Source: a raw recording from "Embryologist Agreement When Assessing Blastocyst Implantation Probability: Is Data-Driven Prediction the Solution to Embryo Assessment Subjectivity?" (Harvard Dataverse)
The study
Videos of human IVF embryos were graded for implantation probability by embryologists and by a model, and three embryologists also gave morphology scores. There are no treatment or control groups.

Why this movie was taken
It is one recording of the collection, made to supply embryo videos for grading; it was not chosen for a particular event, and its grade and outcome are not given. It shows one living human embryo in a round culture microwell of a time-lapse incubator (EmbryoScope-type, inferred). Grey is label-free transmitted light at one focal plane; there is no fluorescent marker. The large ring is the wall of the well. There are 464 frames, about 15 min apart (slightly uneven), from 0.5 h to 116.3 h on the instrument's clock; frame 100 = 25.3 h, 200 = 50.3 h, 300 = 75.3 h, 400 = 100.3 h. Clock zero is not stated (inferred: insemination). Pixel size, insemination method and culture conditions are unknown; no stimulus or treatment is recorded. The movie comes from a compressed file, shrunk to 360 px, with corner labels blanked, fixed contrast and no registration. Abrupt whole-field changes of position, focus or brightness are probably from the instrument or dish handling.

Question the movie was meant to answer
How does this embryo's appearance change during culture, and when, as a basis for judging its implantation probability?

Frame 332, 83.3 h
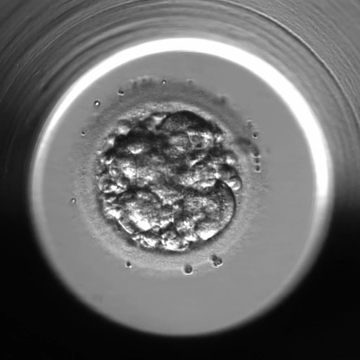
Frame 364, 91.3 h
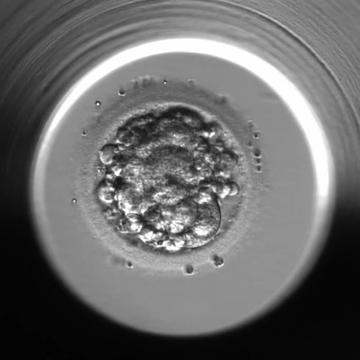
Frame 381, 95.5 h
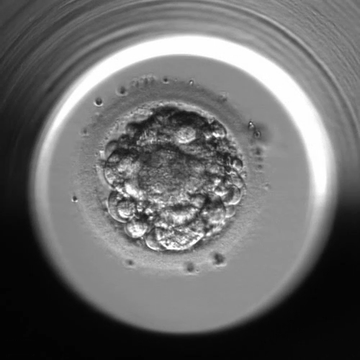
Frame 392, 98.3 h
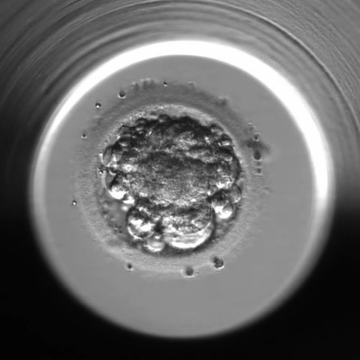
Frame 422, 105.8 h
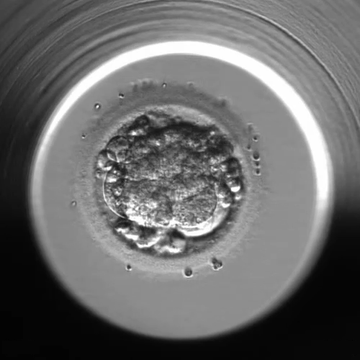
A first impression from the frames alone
Clear shells appear around several peripheral bodies at about the same time as the clear crescent. Seen: at 95.5-96.3 h at least one peripheral body looks nested, with a round granular core inside a wider clear membrane. By 98.3-99.5 h the partly separated cell has a bright clear crescent, and neighbouring bodies also look clear-rimmed. The cell at that position shows no such crescent at 96.3 h. Inference: a shared cause, such as osmotic swelling, detachment of membrane from cortex or cytoplasmic retraction, may fit better than polarization of one cell, because probable anucleate fragments do not obviously need apical polarity. A focus change around 95.5-98.3 h exaggerates edges and weakens the timing.

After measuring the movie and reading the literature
Clear rims around two bodies, hours apart
In one fragmented human embryo, a cell gained a clear rim within about half an hour just before the embryo compacted, but the clearest shell on another body was already there nearly five hours earlier, so these two do not share one onset.

The tests that would settle the cause come first: focal stacks, membrane and mitochondrial labels, an osmotic step and a handling log. None can be run here. What follows is one embryo, with two bodies timed.

This embryo cleaves irregularly, sheds many fragments and compacts late. The first reader proposed that several peripheral bodies gained clear shells together with a bright crescent on one partly separated cell, through a shared cause such as osmotic swelling.

The crescent is seen. At 96.8-97.5 h granules reach the cell's outer edge; an arc appears at 97.8 h, and by 98.3-98.5 h a smooth bright zone lies outside it. Texture in the outer cap, relative to deeper in the cell, falls from 1.1-1.7 to 0.46-0.91, and the outer edge does not advance. Clearing within an existing outline is likelier than swelling, but one plane cannot show that both parts belong to one cell.

Several measurements weaken this. The crescent emerges as focus recovers. Frames 378 and 392, at similar wall values, differ as expected, yet one ray at 378 already met the criterion, and zona debris shows the plane was not restored. Measured support lasts about 5 h: the ray count drops after frame 400 and the smooth patch falls to its starting level at 418-420 before recovering. Persistence to about 107-109 h is by eye. Bright zones may also be clipped.

The nested shell is earlier. Its arc is visible at 93.0-93.5 h, before the focus excursion and about 4.8 h before the crescent, with no evident growth. These two bodies therefore do not share an onset. Against my reading, another lower-left body looks clear-rimmed around frames 390-397, so a smaller group could still share a trigger. The remaining bodies were not timed.

In 1 of 3 other movies, ISUK_670, thin rims appear outside two cells at 98.0-99.5 h during compaction, without a focus excursion by the wall measure. This fits a compaction-related change, but it was judged by eye, the lower rim lasted about an hour, and the field had shifted hours earlier.

I favour local withdrawal or clearing of granules in one blastomere (45%) over overlap or focus (28%) and shared swelling (12%). Mechanism, including polarity, is untested. The record does not mention it; the paper was unavailable. The nearest opened work follows vacuole-bearing cells through compaction; what is left as new is a timed surface crescent in one cell. Interest is low.

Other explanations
For the crescent:
1. Overlap or focus, a clear bleb or fragment lying behind or beside a granular cell: 28%. For: a line crosses this body at 380-381, the final plane differs, overlap-like arcs at 56-59 h. Against: it outlasts the excursion, and frame 378 differs from 392 at a similar wall value.
2. Shared osmotic swelling or handling at 95-98 h: 12%. For: onset during the excursion, a second lower-left body clear-rimmed around 390-397, two rims in ISUK_670 within about an hour. Against: the nested shell precedes the excursion, and the crescent's outer edge does not expand. It could still apply to a subset of bodies.
3. Bleb or membrane detachment from the cortex in this cell: 9%. For: smooth clear cap. Against: no outward bulge, hours-long life.
4. Vacuole or early cavity fluid: 6%. For: clear compartment. Against: it fades before a cavity is seen.
Apical polarity is one possible cause of (a); no marker, so untested.

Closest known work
Nearest opened: PMC9627164 (passages), which follows vacuole-containing cells on days 3-4 as they join or stay out of compaction. Same: time-lapse human embryos, a clear compartment in a blastomere that can join compaction. Differs: vacuoles, not a surface crescent. Left as new: only the timed surface crescent in 1 cell.
PMC9883889 (opened, passages): included, excluded and extruded cells at compaction, EmbryoScope, 15 min. Differs: no clear crescent in the passages read.
PMC8514238 (opened, passages): apical F-actin then PARD6 at the 8-16-cell stage. Same: stage and free surface. Differs: stained proteins; no organelle-free crescent in the passages read.
PMC8836137 (opened, passages): review of fragments with varied organelle content and blebbing. Differs: no timed shell in the passages read.
PMC8620661 (not opened, abstract): cytoplasmic halo during fertilisation. Same: a named halo. Differs: stage.
PMC10065773 (not opened, abstract): osmolality of culture media; background for rival 2.

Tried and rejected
Same onset for the crescent and the nested shell: rejected (1 pair, about 4.8 h apart). A shared onset for a smaller subset is not excluded. Pure focus artefact for the crescent: not favoured, not excluded. Excerpting: one plane per time could create a false crescent by overlap or defocus; shrinking, compression and fixed contrast could hide fine texture and clip bright zones; no averaging or projection over time was used in the measurements except the spatial smoothing and column or ray averaging. Fixed radial kymograph: saturates and the outline moves, not used. Tracked ray ratio: weak after frame 400. Core and shell areas not segmented. Whether the earlier two excursions brought shells was not counted. Ten searches found no such crescent; an eleventh was refused, so absence from print is weakly tested.

